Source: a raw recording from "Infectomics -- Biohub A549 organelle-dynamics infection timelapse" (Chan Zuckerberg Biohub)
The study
Live A549 human lung adenocarcinoma cells carrying fluorescent reporters are imaged in 3D over time on Mantis, a combined label-free and light-sheet microscope, to follow organelles with and without Zika or dengue virus. With this marker the record lists uninfected control (9 fields, well B1) and dengue virus, MOI 5 (9 fields, well B2).

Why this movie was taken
It is one of many fields collected as the untreated comparison; no virus or vehicle was added, and it was not chosen for any event. Top: fluorescence, green = H2B (nucleus), magenta = CAAX (plasma membrane). Bottom: label-free phase of the same field, one plane. No channel reports infection. 44 frames, 28.1 min apart, from 4 h to 24.13 h after the other wells were infected (taking the archive's time as the first frame); 0.182 µm per pixel. Fluorescence is a projection that may not span the cells' whole depth, reduced in size, gamma 0.7, fixed contrast; the brightest parts can saturate. Bleaching, drift and focus are uncorrected, so brightness changes need not be biological. Fields of one well may overlap.

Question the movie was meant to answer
How do the nuclei, plasma membrane, shape, position and number of uninfected A549 cells behave over about 20 h, as a baseline for infected wells?

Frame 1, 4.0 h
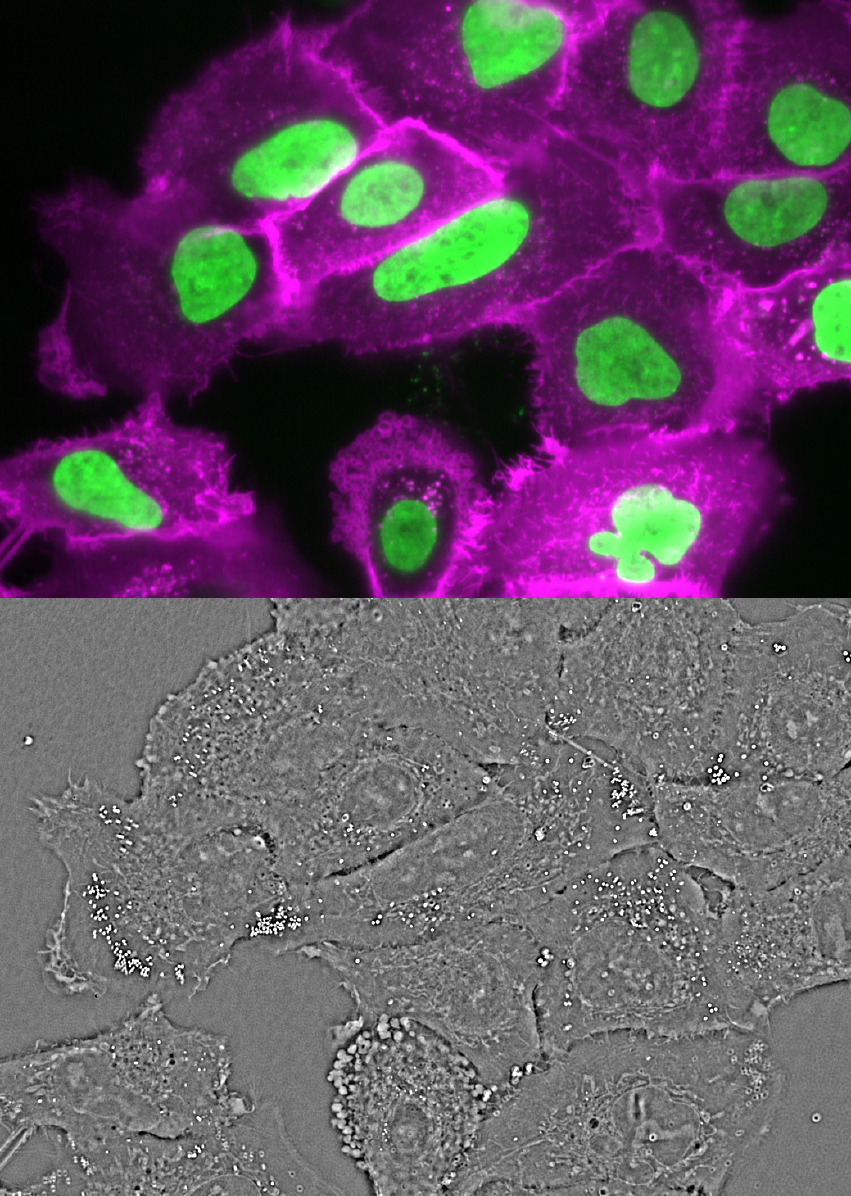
These are A549 cells, a lung adenocarcinoma line with alveolar type II-like traits, growing as a loose epithelial island with free edges. H2B is built into nucleosomes, so it reports chromatin and would reveal mitosis or nuclear collapse. The CAAX tag is lipid-anchored to the inner face of the plasma membrane, so it outlines contacts, protrusions and some internal vesicles. With no virus added, the next 20 h should show how much migration, division and death occur anyway.

Nearly all the cells are in interphase: their nuclei are smooth and oval, with H2B-poor patches that are probably nucleoli, and no condensed chromosomes are visible. CAAX is strongest where neighbours abut and their membranes overlap or stand upright, while free edges bear ruffles and fine spikes. Refractile granules in the cytoplasm are probably lipid droplets; in other work, A549 cells showed only lipid droplets at 11 days of culture and lamellar bodies by 21 days (PMC5085087), so those are less likely in a growing culture.

The population is already uneven before any treatment. One lower cell has a deeply lobed nucleus, perhaps from an earlier faulty division. Its neighbour is ringed by round, membrane-bound blebs or vesicles, suggesting stress or strong cortical contraction. The dark central gap is partly occupied: phase shows a spread cell there with almost no reporter, so fluorescence alone would undercount cells.

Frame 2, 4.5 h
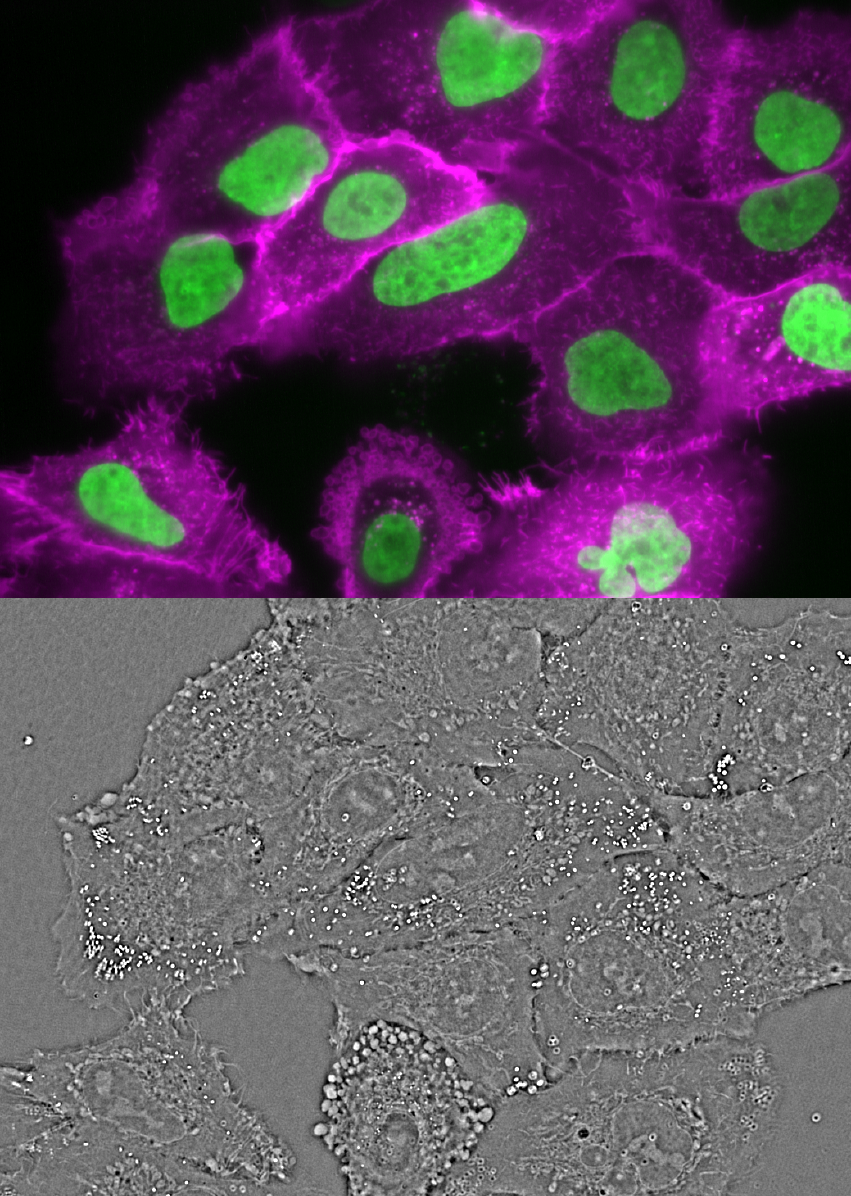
The island is rearranging without visible division or death. Several upper nuclei move toward the free left margin, typically by 2 to 4 µm, while the elongated one barely shifts, and the separate lower-left cell moves about 5 µm the opposite way, toward the gap. Stage drift cannot move neighbours in opposite directions, so this is real migration, although drift of up to about 1 µm may add to each displacement. At the left margin, the cell has lost its thick ruffle and now has a flatter edge, while the lower-left cell has advanced its spiky right end. Such turnover probably reflects local actin assembly and retraction, changing faster than the 28-minute sampling.

The blebbed cell keeps its ring of membrane-bound spheres and an oval, uncondensed nucleus, which argues against advanced apoptosis. Single blebs in other cells usually last minutes, so these are either repeatedly renewed or unusually stable. The lobed nucleus stays lobed without fragmenting, so this is not rapid collapse. H2B dims in many nuclei at once, more likely bleaching or focus than chromatin loss.

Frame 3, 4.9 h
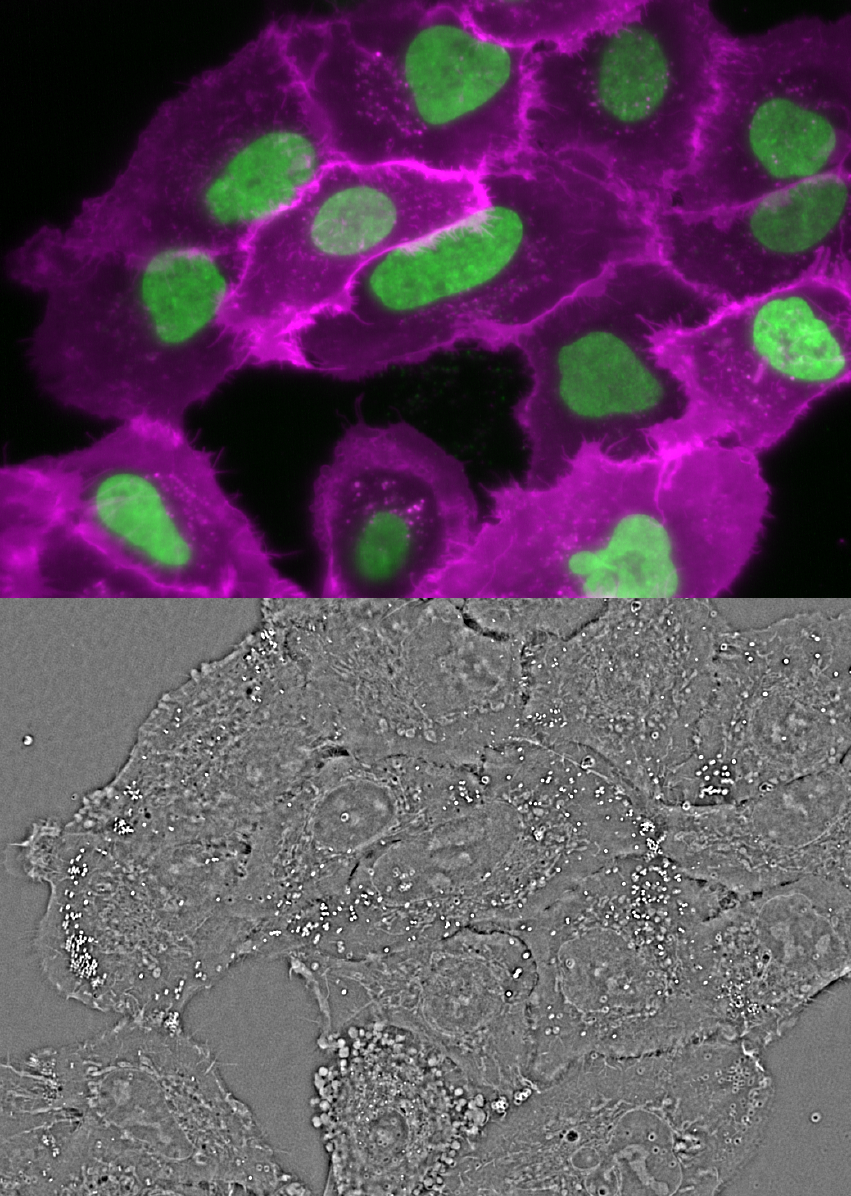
The island keeps spreading toward its free left margin. The two left-hand nuclei and the upper one follow that direction while the elongated nucleus stays almost in place, so cells are changing position relative to one another. At the margin a new ruffled protrusion has formed, visible in CAAX and phase, so the flattening noted earlier was one phase of a protrusion-retraction cycle, probably driven by Rac and Arp2/3-dependent actin assembly. On the right, the cell with bright H2B has also shifted its nucleus inward, toward its neighbours.

The lobed-nucleus cell has not suddenly flattened: phase shows nearly the same outline as before, so the exchange of short surface projections for an even CAAX sheet with a spiky rim most likely reflects focus moving to the basal membrane. Likewise, the blebbed cell's spheres fade from CAAX over much of its rim, leaving rings mainly on one side, but persist all round in phase, so they probably sit above an adherent base. No nucleus condenses or divides.

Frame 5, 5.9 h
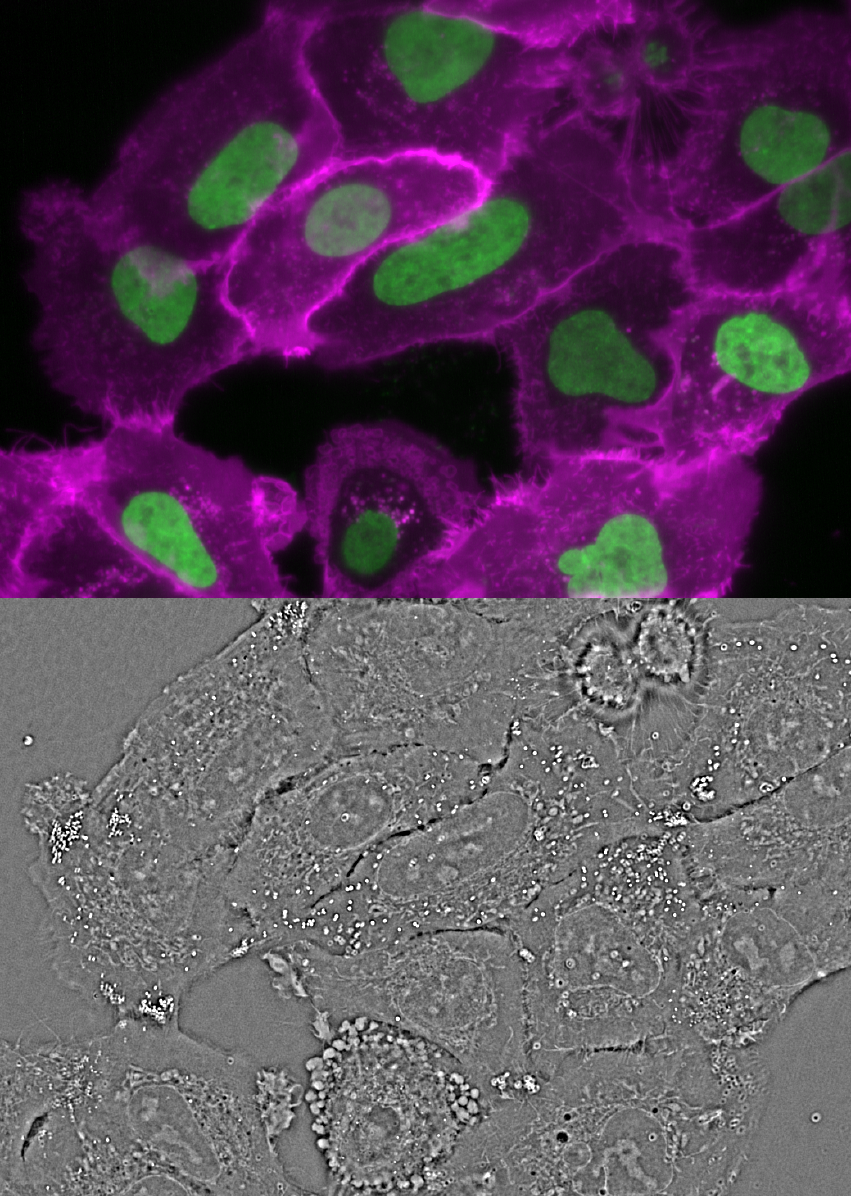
The island makes its first visible division. The upper cell, in interphase at 4.9 h, had rounded and condensed its H2B-marked chromatin into clumps by 5.4 h, probably prophase or prometaphase. By 5.9 h it is two abutting round daughters, each with a small H2B mass, so metaphase, anaphase and furrowing fell within one 28-minute gap. Paired, similar-sized bodies after ordered condensation favour mitosis over apoptotic fragmentation. The daughters' H2B looks weak probably because rounding lifts chromatin beyond the projected depth.

CAAX-lined retraction fibres radiate from the pair to the former footprint. In other cells, such fibres keep adhesion while cortical actomyosin and osmotic pressure round the cell, and later guide respreading.

Elsewhere, the lower-left cell throws a folded ruffle into the gap toward the blebbed cell, whose spheres again show as CAAX rings, supporting a focus effect earlier. The left-margin ruffle had flattened and re-formed, consistent with cyclic protrusion.

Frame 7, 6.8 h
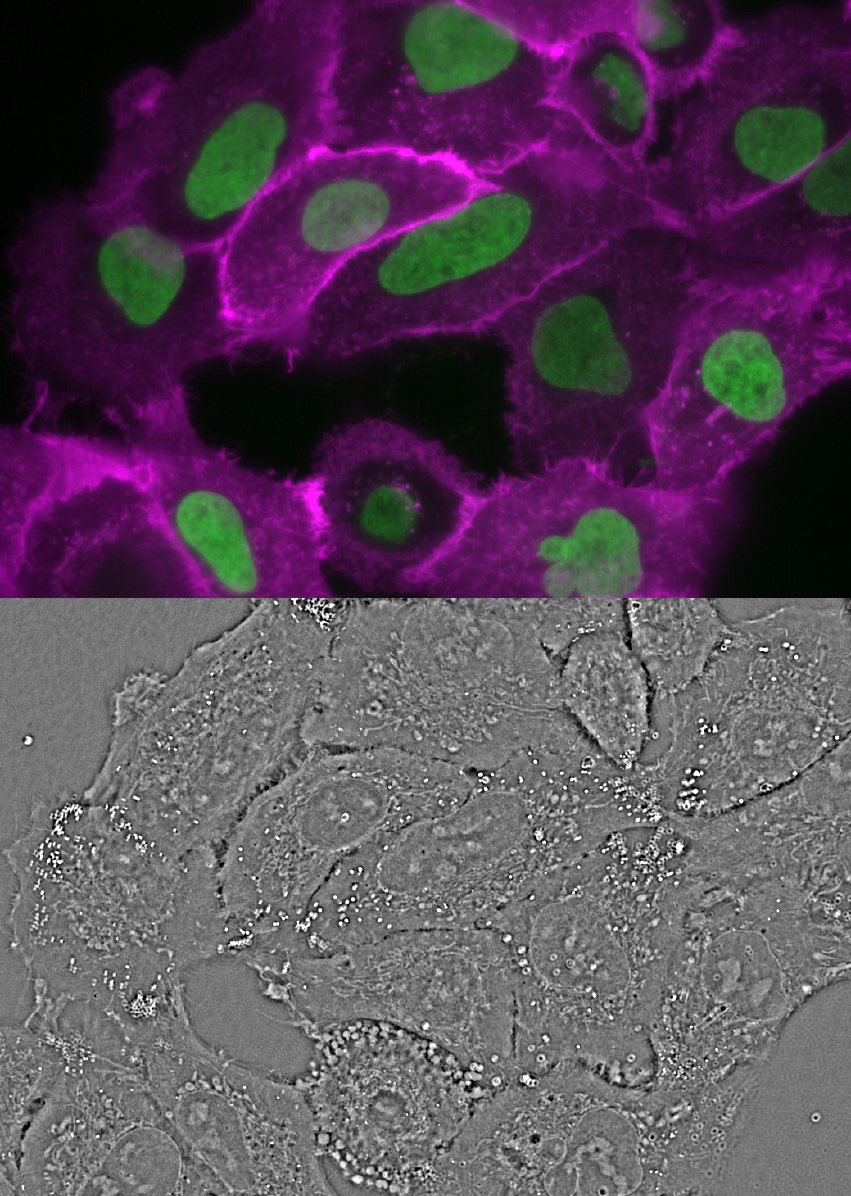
The two daughters have left mitosis and are re-entering the epithelium. By 6.3 h both round bodies had flattened and most of the radiating retraction fibres were gone, although phase still shows a short fringe and a few fibres across the uncovered notch between the daughters. The daughter fully in view became a teardrop outlined by CAAX, wedged between neighbours, and it changed little by 6.8 h, so the first respreading was fast and then slowed. Each now holds a distinct H2B mass, supporting the view that rounding had hidden chromatin from the projection. The visible daughter's chromatin is still narrow and uneven, so its nucleus is probably still decondensing and expanding. Abscission cannot be judged here.

The lower-left cell has crossed to the blebbed cell. Its folded ruffle reached the neighbour by 6.3 h, and by 6.8 h the remaining slit had become a spiky, CAAX-rich contact as its nucleus advanced the same way. Overlapping membranes, and possibly a nascent cadherin junction, would explain that brightness. Phase shows the remaining bare pocket shrinking, while the left-margin cell keeps spreading outward.

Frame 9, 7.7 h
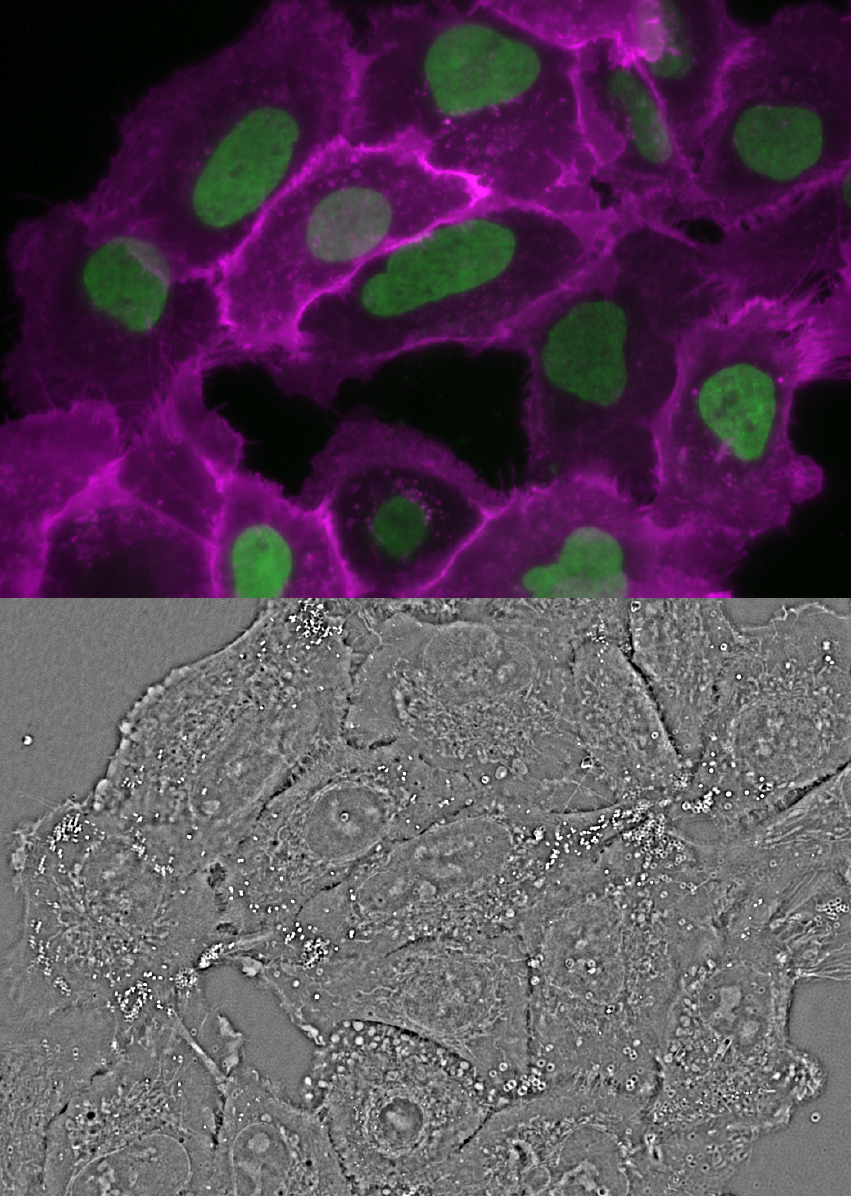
The visible daughter enters a second phase of respreading. It was still a compact teardrop at 7.3 h, but by 7.7 h its bright CAAX rim has broadened into ordinary contacts, phase shows a wider, flatter body, and its H2B mass is longer and smoother. Cortical relaxation and new adhesions probably spread the cell while its chromatin continues to decondense.

The new contact between the lower-left and blebbed cells narrows from a spiky band to a thin line and holds, which fits a maturing junction, although cadherin is not labelled. Behind that advancing cell a hole opens at 7.3 h, and CAAX-bearing protrusions have filled it by 7.7 h. The blebbed cell's spheres now crowd the rim facing the dim cell and have thinned elsewhere, so they are not a fixed ring.

The upper-left cell swaps its ruffle for a beaded edge. Its nucleus shifts inward by less than 2 µm, which stage drift could largely explain, so retreat is unproven, while the far-left nucleus keeps moving outward. On the right, one nucleus leaves the field, and the bright-H2B cell grows a thick protrusion at its free edge.

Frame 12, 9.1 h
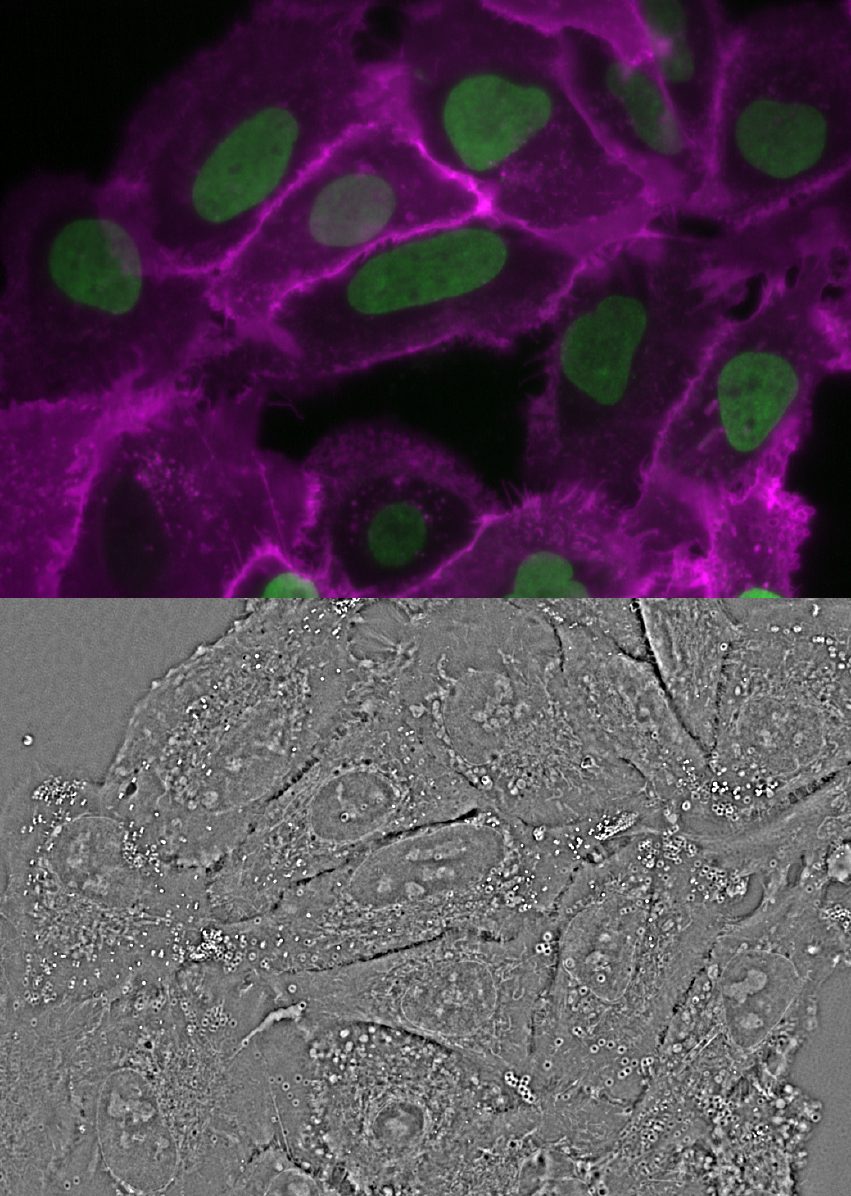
The island is closing its internal space. The bare pocket beside the blebbed cell shrinks stepwise through 8.2 and 8.7 h, and by 9.1 h phase shows continuous cytoplasm there, with a ridge where membranes probably overlap or fold. The cell that fills it has a broad CAAX sheet but almost no H2B: its nucleus is a shadow in fluorescence yet clear in phase, with nucleoli. It advances as the H2B-bearing lower-left cell slips partly out of view, so neighbours are exchanging places.

The bright-H2B cell has withdrawn its thick protrusion by 8.2 h, while fibres span openings at its upper contact. These openings shrink, and its border with the central neighbour straightens, probably as overlapping membranes settle under tension. Below it, another cell enters with a CAAX-rich, vesicle-like or blebbing margin; too little of its nucleus shows to tell motility from stress.

The central nucleus becomes notched without condensing, probably reflecting cytoskeletal forces. The far-left cell keeps spreading outward, its nucleus advancing about 6 µm from 7.7 to 9.1 h, well beyond the small drift in this interval.

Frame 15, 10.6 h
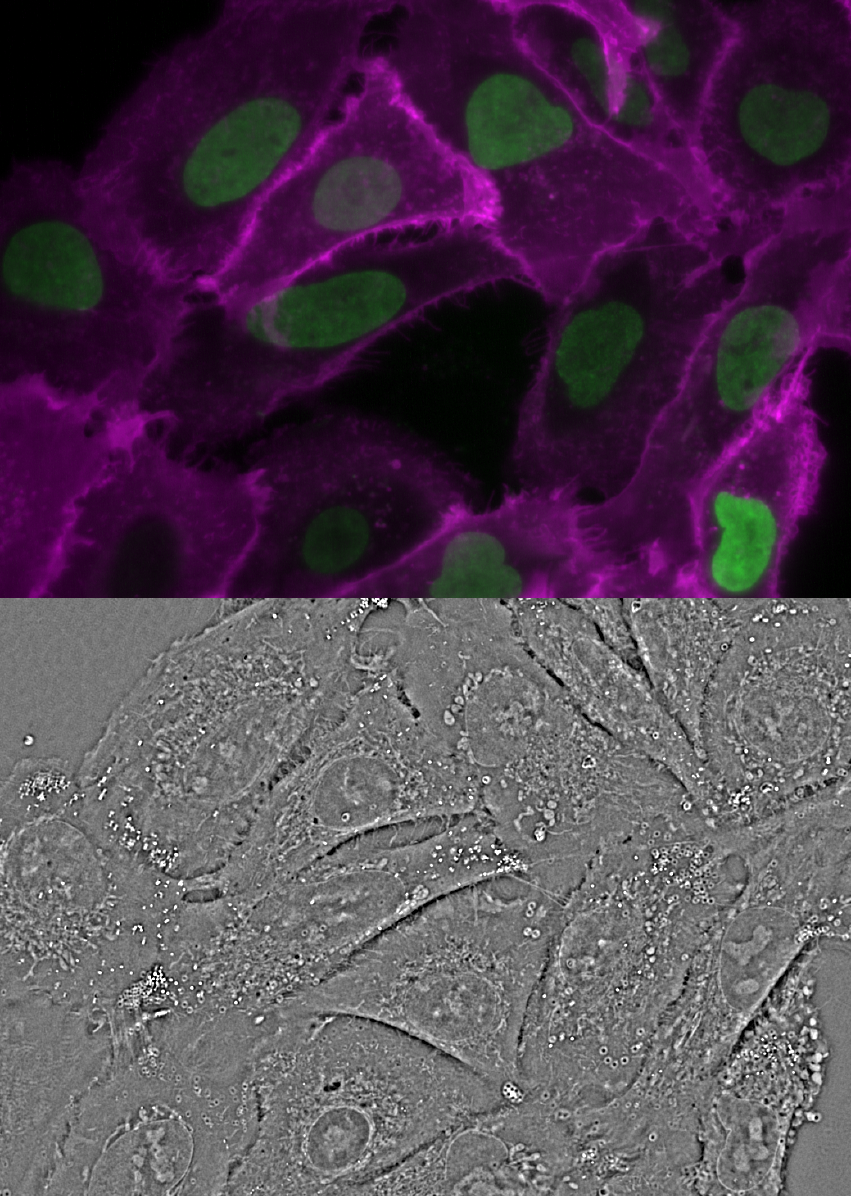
The blebbed cell is calming down and spreading: in phase its crowd of surface spheres thins by 9.6 h and is nearly gone by 10.1 h, leaving a flat cell with an intact nucleus that shifts left. The blebbing was therefore reversible, not a step toward death; its cortex probably regained a firmer hold on the membrane as adhesion grew.

The elongated-nucleus cell, long almost stationary, now migrates toward the far-left cell. Its nucleus hardly moves before 9.6 h, then covers over half its own length by 10.6 h, while the rear tapers and trails fine fibres. The nearly unlabelled cell spreads into the vacated space.

The cell entering at the lower right proves motile: it advances along the bright-H2B cell's free edge, forming a CAAX-rich border. Its vesicle-like margin fades and partly returns, and its strongly H2B-labelled nucleus is indented but uncondensed. The central nucleus loses most of its notch, supporting a reversible mechanical deformation.

